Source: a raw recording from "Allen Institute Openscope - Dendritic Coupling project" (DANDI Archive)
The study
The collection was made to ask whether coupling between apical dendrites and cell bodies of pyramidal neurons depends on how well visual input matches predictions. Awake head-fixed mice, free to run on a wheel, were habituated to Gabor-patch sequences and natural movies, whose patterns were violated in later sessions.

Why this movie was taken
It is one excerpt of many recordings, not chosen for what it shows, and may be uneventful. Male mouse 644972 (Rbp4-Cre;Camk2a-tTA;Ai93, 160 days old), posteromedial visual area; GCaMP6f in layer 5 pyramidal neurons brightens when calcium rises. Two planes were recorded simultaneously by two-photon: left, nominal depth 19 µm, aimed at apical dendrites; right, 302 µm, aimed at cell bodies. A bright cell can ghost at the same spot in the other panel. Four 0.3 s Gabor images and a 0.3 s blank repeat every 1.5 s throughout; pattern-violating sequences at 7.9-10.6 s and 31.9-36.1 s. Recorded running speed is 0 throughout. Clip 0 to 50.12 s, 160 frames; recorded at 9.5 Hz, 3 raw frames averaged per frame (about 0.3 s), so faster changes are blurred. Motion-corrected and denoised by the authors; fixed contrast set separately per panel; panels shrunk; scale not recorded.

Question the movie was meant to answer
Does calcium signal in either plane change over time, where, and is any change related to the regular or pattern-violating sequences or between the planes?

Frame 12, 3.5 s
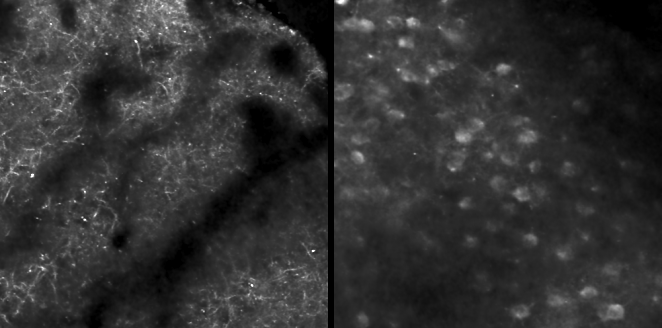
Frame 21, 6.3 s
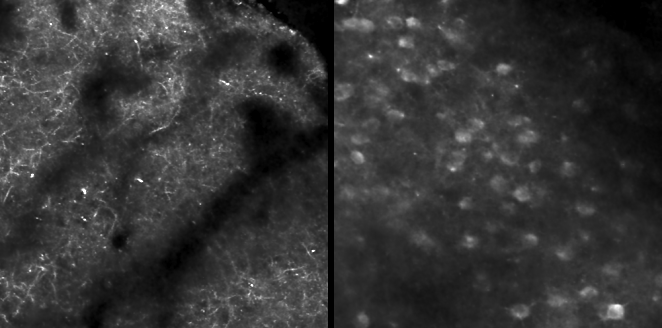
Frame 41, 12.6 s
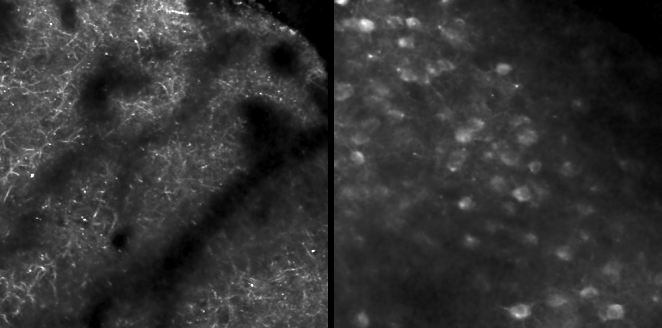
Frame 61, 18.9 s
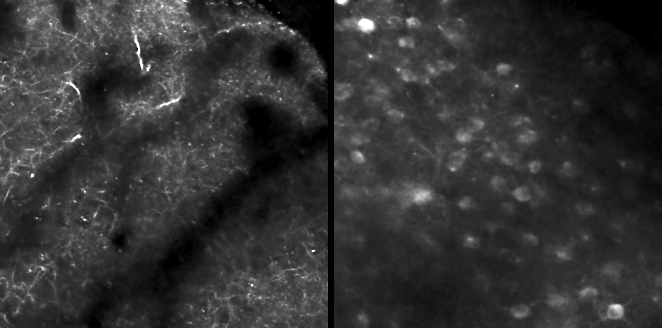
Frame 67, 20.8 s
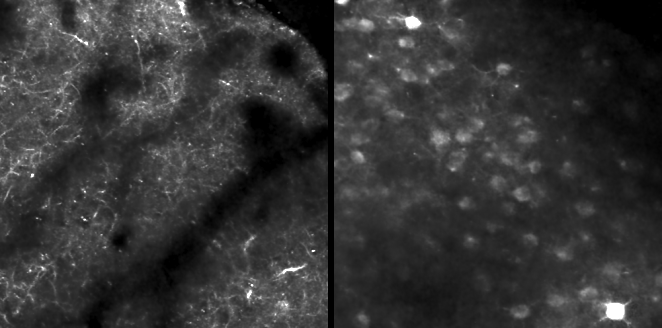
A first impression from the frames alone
One frequently active soma may fire preferentially early in the image sequence, although the field average shows no locking. Seen: this cell is bright at 2.8, 6.9, 9.8, 14.2, 18.6-18.9, 38.1 and 50.1 s and more weakly at 47.3 s. The notes put an edge cell's onsets at 0.6, 2.2, 9.5 and 24.6 s; that is probably this cell, but its identity needs confirming. Modulo 1.5 s, most onsets fall at about 0.5-0.9 s. If both violations (7.9 and 31.9 s) begin at a sequence start, that start has phase 0.4 s, so the onsets cluster over roughly the first and second images. The cell is silent in many cycles, so any response would be unreliable and lost in a field average. Inference: a sparse, probabilistic image- or position-tuned neuron. I found the phase after looking, and the sheets show selected frames, so chance is possible.

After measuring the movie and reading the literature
One neuron fires as each image sequence begins
In one 50-second recording, one deep-layer nerve cell in a mouse's visual cortex brightened near the start of the repeating picture sequence in 17 of about 32 repeats, probably an ordinary but unreliable visual response; a day later what appears to be the same cell no longer did so.

Untested first: which image drives this cell, and whether orientation decides its failures, cannot be determined without the stimulus table and full session. The cell's presumed match one day later is not locked (0 of 1).

What is seen is one soma in one 50 s excerpt. It is separate from its touching neighbour and from the bright corner spot. Its calcium signal repeats at 0.665 Hz, the sequence rate, with best period 1.50 s and mean half-rise 0.15 s after the inferred sequence start. It responds in the first 0.9 s of 17 of about 32 cycles; the same window moved 0.6-0.75 s later catches 2 of 32. Both halves of the clip agree, and removing violation periods leaves the locking. Of 56 somata it ranks first, and none reaches its score at any of 31 control frequencies. Interval shuffles are less decisive at high thresholds (p 0.024-0.037).

Parts of the note were wrong. The 24.6 s onset belongs to an edge cell. The cell is less sparse than selected frames suggested. Superficial neuropil carries a 1.5 s rhythm, so the field is not free of locking.

Processing does not explain it. Three-frame averaging blurs timing to 0.3 s, so the image cannot be named, but it weakens a 2.5 Hz alias to a quarter. Motion is at most 0.05 px SD, and the same superficial spot is not locked. Contrast clipping hides peak size. The excerpt is 50 s of a session of about an hour, so stability is unknown.

The best reading is an ordinary, unreliable response to the first Gabor image, about 0.65. A few locked spots also occur in the other three violation Gabor movies (2 of 57, 3 of 66, 2 of 71; some very weak), but in 0 of 72 in a regular-only movie of this mouse and 0 of 36 in a natural movie. Their phases differ, so no general first-image rule follows. In the sister V1 study Gabor positions were resampled daily and orientation redrawn each repeat; if so here, the next-day loss and missed cycles would follow. A cell marking sequence start whatever the image remains possible.

Violation cycles were larger (275 against 83 units), but with 5 such cycles p = 0.10. No prediction-error claim follows.

The nearest paper opened, PMC10192216, already describes sequence-responsive ROIs (Fig. 5a caption). What is left is one example in PM: a new case of a known kind.

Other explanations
1. Sequence-start or blank-to-image cell, whatever the image: fits the phase equally well. Loss of locking next day (1 cell, matched by patch r = 0.89) argues mildly against. About 0.2.

2. Response to a later image or to the offset of the previous sequence, if the assumed sequence start is wrong. About 0.1.

3. Chance after choosing an active cell: 0 of 31 control frequencies over all 56 cells, block shuffle 0 of 4000; interval shuffle is weaker at high thresholds (0.024-0.037). About 0.02.

4. Imaging artefact. Residual motion is at most 0.05 px SD and its locking is weak (0.1-2.6; correlation with cell A at most 0.26 in size). The dark corner has ratio 2.8. The same superficial spot correlates 0.56 with cell A but its ring does too (0.47), with slope 0.06 and no locking (0.97); crosstalk from above cannot be the cause. About 0.01.

5. Intrinsic rhythm at 0.667 Hz, or an alias of about 2.5 Hz (breathing or pulse range): averaging leaves only 25% at 2.5 Hz, and an alias would not hold phase or spare neighbours. About 0.02.

6. Adjacent cells mixed: rejected.

7. Violation enhancement: median 275 units in 5 violation cycles against 83 in regular ones, p = 0.10. Not established.

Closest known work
Nearest, opened: PMC10192216. Same: 1.5 s A-B-C-D-gray Gabor sequences, L5 somata, and per-sequence traces of ROIs consistently responsive to the sequence. Differs: V1, other mice; no first-image preference or response probability in the passages read. What is left as new: one such cell in PM, with its response fraction and lost locking next day.

PMC10860604 (opened at passages): same stimulus family in V1; matching against violating responses over days. Differs: V1, violation selectivity.

PMC12696618 (opened at passages): sequence plasticity in anterior cingulate reflects familiarity with the first stimulus. Differs: evoked potentials, another area.

PMC8114876 (opened at passages): trial-to-trial variability and inclusion criteria decide which cells count as responsive. Differs: layer 2/3, gratings.

PMC8397750 (search abstract only): sparse episodic responses, unstable gain over weeks in V1. Differs: natural movies.

PMC7132908 (search abstract only): threshold stimuli give sparse, unreliable V1 responses. Differs: V1, units.

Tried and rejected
Multiple cells in one ROI; neuropil contamination; chance; motion, crosstalk and aliasing; clustering of silent cycles, not found (18-19 runs against 16-17.5 expected); violation enhancement, p = 0.10, not established; same locking next day, not found.

Failed or limited: a check failed on a library argument. Whole-panel registration in a check wrongly gave zero shift for the deep plane between days; local patch matching (shift -11, -3 px, r = 0.89) replaces it. It puts cell A within about 1 px of the place read by eye. Up to 68% of the cell's pixels clip in some frames, which understates peak size but does not create timing.

Not runnable: image-by-image or orientation test, deconvolution at 9.5 Hz, the full session, pupil or gaze.

